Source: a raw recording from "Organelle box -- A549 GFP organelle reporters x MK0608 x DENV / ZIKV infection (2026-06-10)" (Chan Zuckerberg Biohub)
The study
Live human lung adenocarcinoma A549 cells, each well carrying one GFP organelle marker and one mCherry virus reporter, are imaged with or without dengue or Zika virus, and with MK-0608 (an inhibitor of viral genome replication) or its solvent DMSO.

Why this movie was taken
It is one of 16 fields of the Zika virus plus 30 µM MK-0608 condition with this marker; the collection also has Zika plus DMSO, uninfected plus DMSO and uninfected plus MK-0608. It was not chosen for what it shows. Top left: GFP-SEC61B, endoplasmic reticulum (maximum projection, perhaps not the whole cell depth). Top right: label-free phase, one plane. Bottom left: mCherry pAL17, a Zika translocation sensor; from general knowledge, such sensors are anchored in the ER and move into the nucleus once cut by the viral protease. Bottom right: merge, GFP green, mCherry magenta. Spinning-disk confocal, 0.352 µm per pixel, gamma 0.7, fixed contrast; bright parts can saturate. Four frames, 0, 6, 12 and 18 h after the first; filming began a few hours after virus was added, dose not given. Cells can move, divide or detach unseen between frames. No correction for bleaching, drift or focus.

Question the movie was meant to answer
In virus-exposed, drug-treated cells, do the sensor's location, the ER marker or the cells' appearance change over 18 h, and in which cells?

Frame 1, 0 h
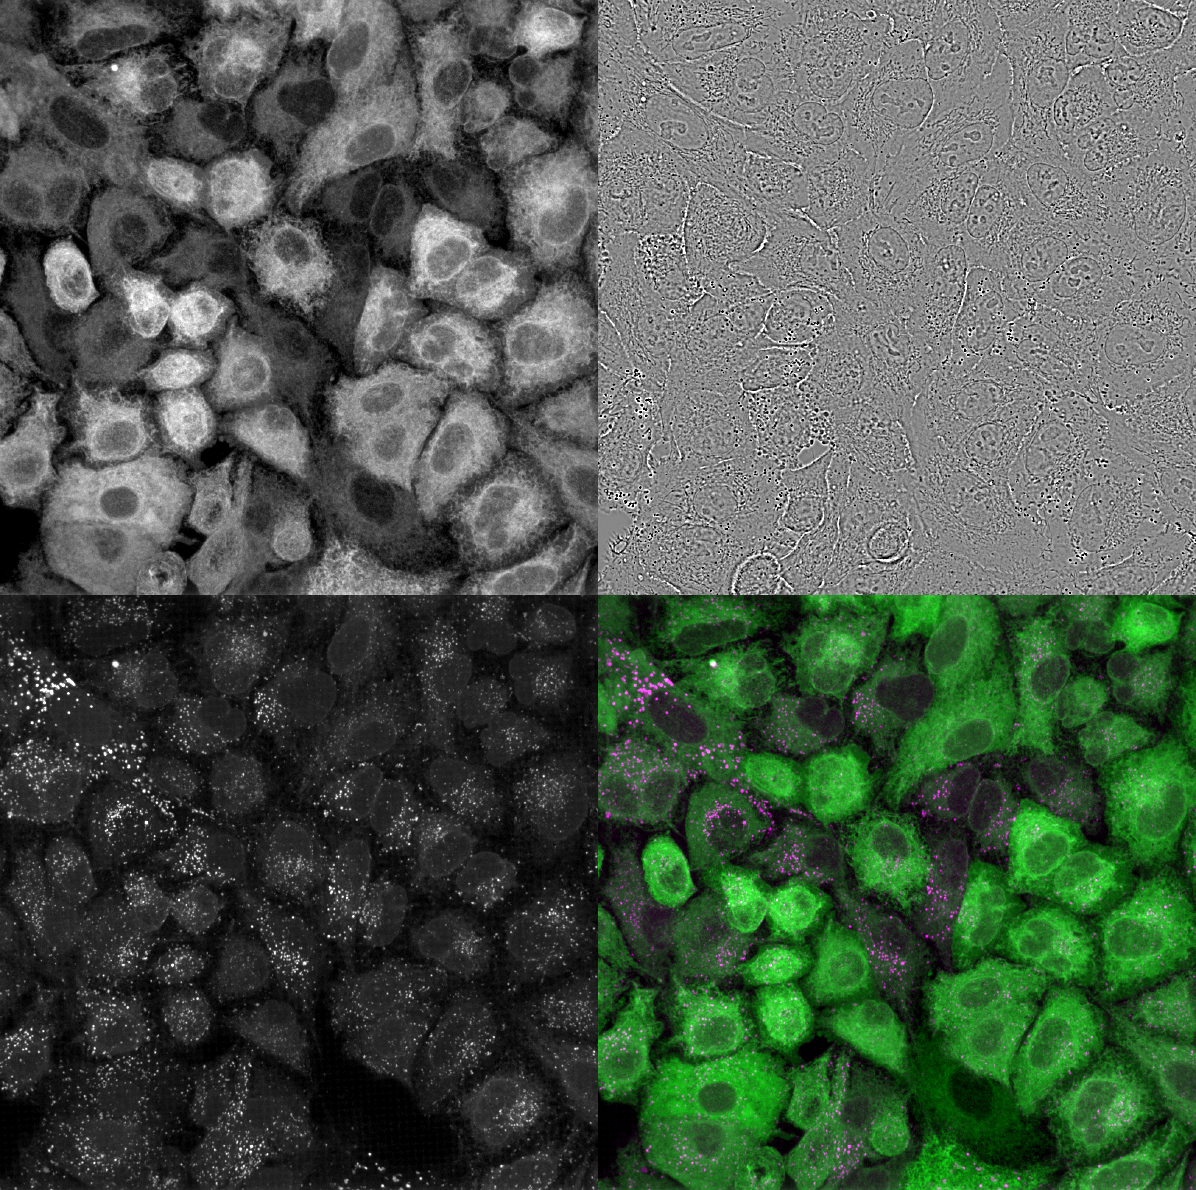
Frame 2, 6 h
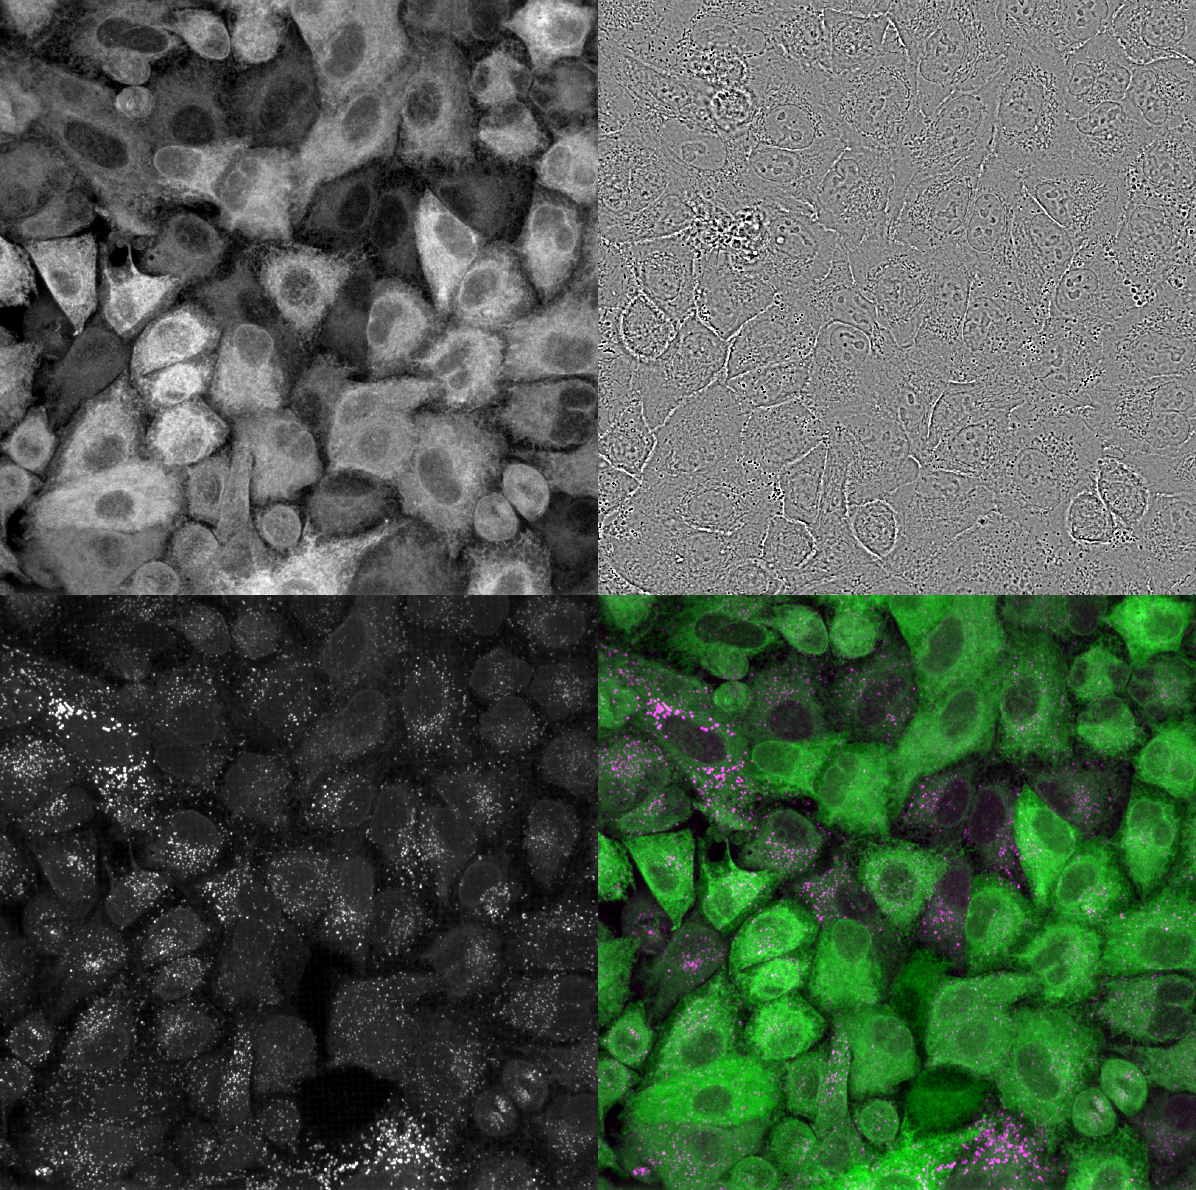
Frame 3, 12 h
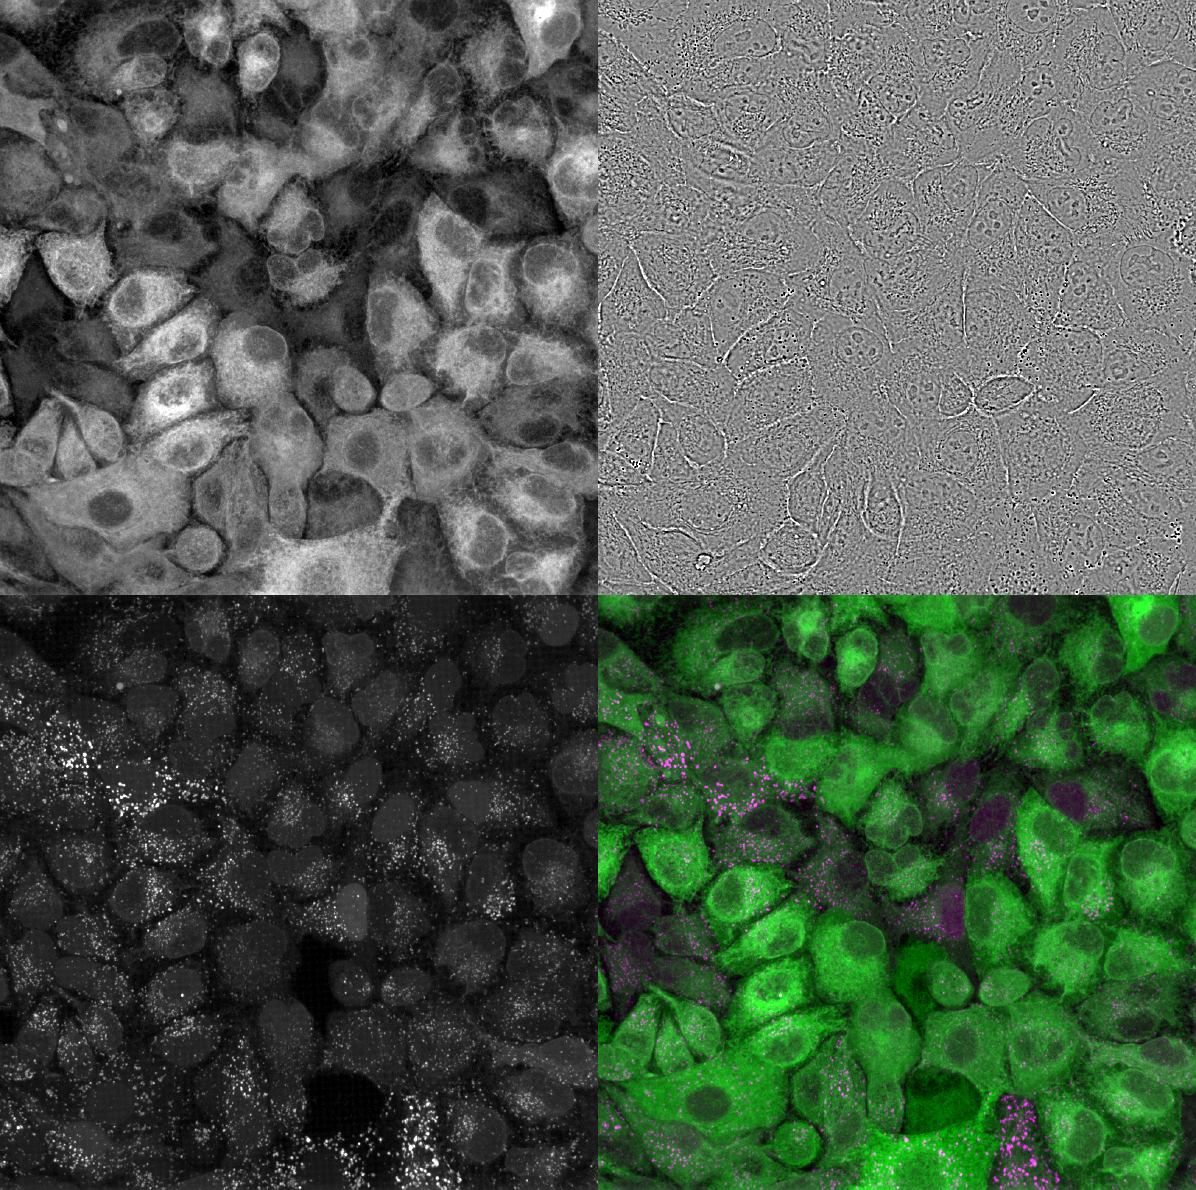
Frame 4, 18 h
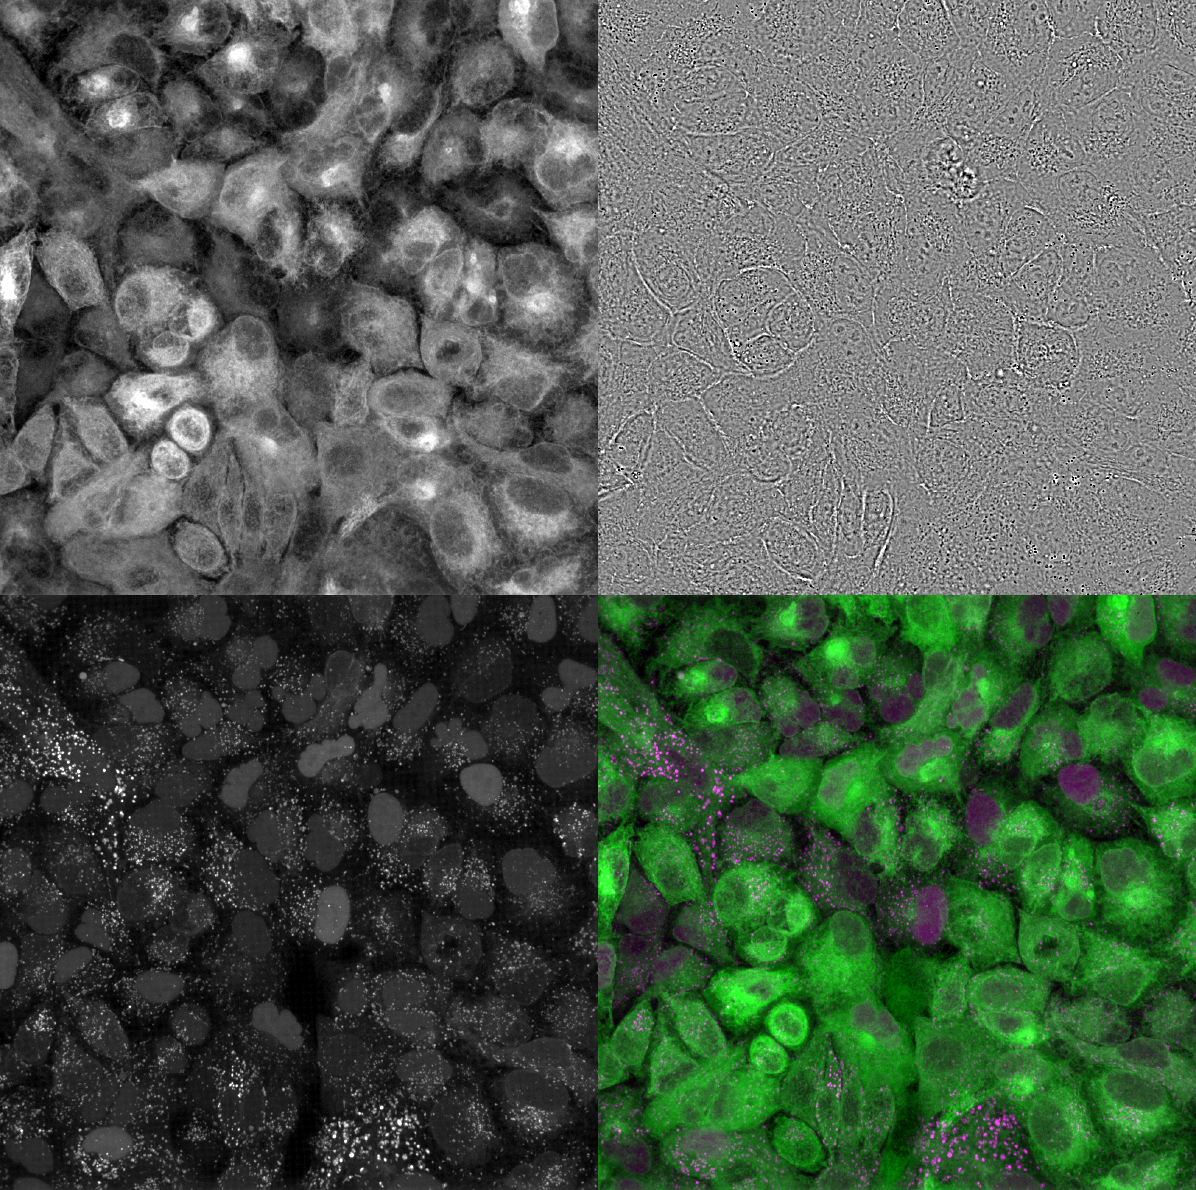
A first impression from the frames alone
Sensor enters many nuclei late, and unevenly, despite the polymerase inhibitor. Seen: one nucleus is clearly filled with mCherry at 12 h. By 18 h about 25 of 57 measurable nuclei hold at least twice the mCherry of nearby cytoplasm, against 1 of 41 and 3 of 49 in uninfected fields, and sensor-free cells stay dark. Known: MK-0608 should block genome amplification but not translation of incoming RNA. Inference: either replication escapes slowly in many cells, or protease made from incoming RNA builds up enough cut sensor over many hours. The wide spread in nuclear brightness could reflect viral dose, drug uptake and phosphorylation, or sensor level. A second field of the well also filled late, so this is not confined to one spot.

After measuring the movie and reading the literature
Zika drug arm: infection sensor fires late
In one well of Zika-exposed lung cells given a drug meant to block copying of the viral genome, a red infection sensor filled 80 of 142 measured nuclei by 18 hours, several hours later than in one field of a well without the drug, which suggests, but does not prove, that infection was delayed rather than stopped.

What is untested comes first: no viral RNA, NS3, uncleavable sensor, drug titration or replicate well is available, so the cause of the late signal is inferred.

The sensor is held in the ER and should reach the nucleus when viral protease cuts it. In the main movie one mid-field nucleus is clearly filled at 12 h and many at 18 h. With puncta removed and a rim-contrast test, 26 of 56 nuclei are filled at 18 h, near the first reader's 25 of 57. Three fields of this one treated well give 3/88, 6/96, 23/125 and 80/142 at 0, 6, 12 and 18 h. Two uninfected fields give 5/65 at 18 h, several of them outline errors, none plainly filled by eye. The late filling is real and goes with virus.

The missing comparison was virus with solvent. In one field, 8/19 nuclei are filled at 6 h, 20/28 at 12 h and 25/31 at 18 h. The treated well trails by roughly 9 h, 7-11 h by field, but with one well per arm dose or density could contribute.

The spread in brightness is no greater with drug (CV 0.30-0.40) than without (0.21-0.40), so it needs no drug-specific cause.

I favour incomplete inhibition, at about 65%. In Vero cells the compound's EC50 against Zika is 6-20 µM and 22 µM lowers viral RNA by only 1.7 log10; yet 11 µM almost blocked antigen. Filled treated nuclei at 18 h resemble solvent nuclei at 6 h, but only 8 of those exist, and they remain below solvent nuclei at 12 and 18 h (N/C 3.3 against 5.0 and 6.8). Delay and slowing cannot be told apart.

ER evidence is mixed. Filled treated cells gather more ER by the nucleus when pooled, and in two fields with strict masks, but not in the main field (p = 0.20 and 0.57). It would not decide anyway, since Zika nonstructural proteins alone gather ER. Protease from incoming RNA stays open, at about 20%.

Could processing produce this? GFP is a maximum projection and mCherry's depth is not stated, so cytoplasm over a nucleus can add signal and shape ratios. Uninfected fields were handled alike and do not fill. My detector favours filled nuclei, so percentages may be high. Six-hour steps hide onset times.

No paper accompanies the record. The drug's partial potency (PMC4862633) and an equivalent dengue sensor (PMC9640912) are known; the single-cell combination is what remains, a modest result.

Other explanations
1. Protease translated from incoming RNA slowly builds up cut sensor without genome copying (about 20%). For: the drug should not block translation; late onset and lower N/C than DMSO at 12-18 h fit. ER gathering does not exclude it: Zika NS proteins alone cluster ER beside the nucleus and NS3 alone makes a similar structure. Against: 23/125 to 80/142 within 6 h is a steep rise; weak evidence.
2. Lower effective dose or other well differences, not the drug, cause the lag (about 12% as main cause). One well each. Cell cover at 0 h is 0.95, 0.89, 0.67 in D4 and 0.80 in C4, and lag by 18 h is 11.1, 7.3, 8.3 h, longest in the densest field, so density may contribute. Does not explain filling itself.
3. Virus-independent filling, bleaching, focus or projection (<3%): uninfected fields with the same handling do not fill.
4. Unevenness from drug uptake: not needed; DMSO is as uneven. Filled-nucleus level follows remaining cytoplasmic sensor only modestly (rho 0.35, n=80). Dose and uptake untested.
5. Resistant virus: untested.

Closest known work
Nearest: PMC4862633 (opened, passages read): 7DMA, the same compound as MK-0608 (established knowledge), on Zika in Vero; partial dose-dependent inhibition, RNA onset 10-12 h. Differs: other cells, bulk assays, no live sensor.
PMC9640912 (opened, passages read): ER-anchored protease-cut nuclear reporter in dengue; starts about 8 h, half-maximum about 14 h (n=23 cells), ER signal rises, mock unchanged. Differs: dengue, U2OS cells, no polymerase inhibitor in the passages read.
PMC10754076 (opened, passages read): Zika perinuclear ER compartments; NS proteins suffice.
PMC13517270 (opened, passages read): NS3 alone drives a compartment-like structure.
Not opened: PMC11614287, PMC12928577.
Left as new: only a per-cell time course of such a sensor under this drug with Zika in A549.

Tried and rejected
First segmentation counted rims of empty areas; replaced. Field count of ER clumps did not separate conditions (D4_12: 73 at 0 h, 75 at 18 h; uninfected 24-74). ER gathering as a mark of filled cells failed in the main field with stricter masks, so it no longer carries weight. "Delay with an otherwise unchanged course" withdrawn: N/C stays below DMSO at 12 and 18 h. "Uneven because of drug uptake" is not needed. Searches for a polymerase-inhibited flavivirus sensor time course found none; they cover titles and abstracts only.

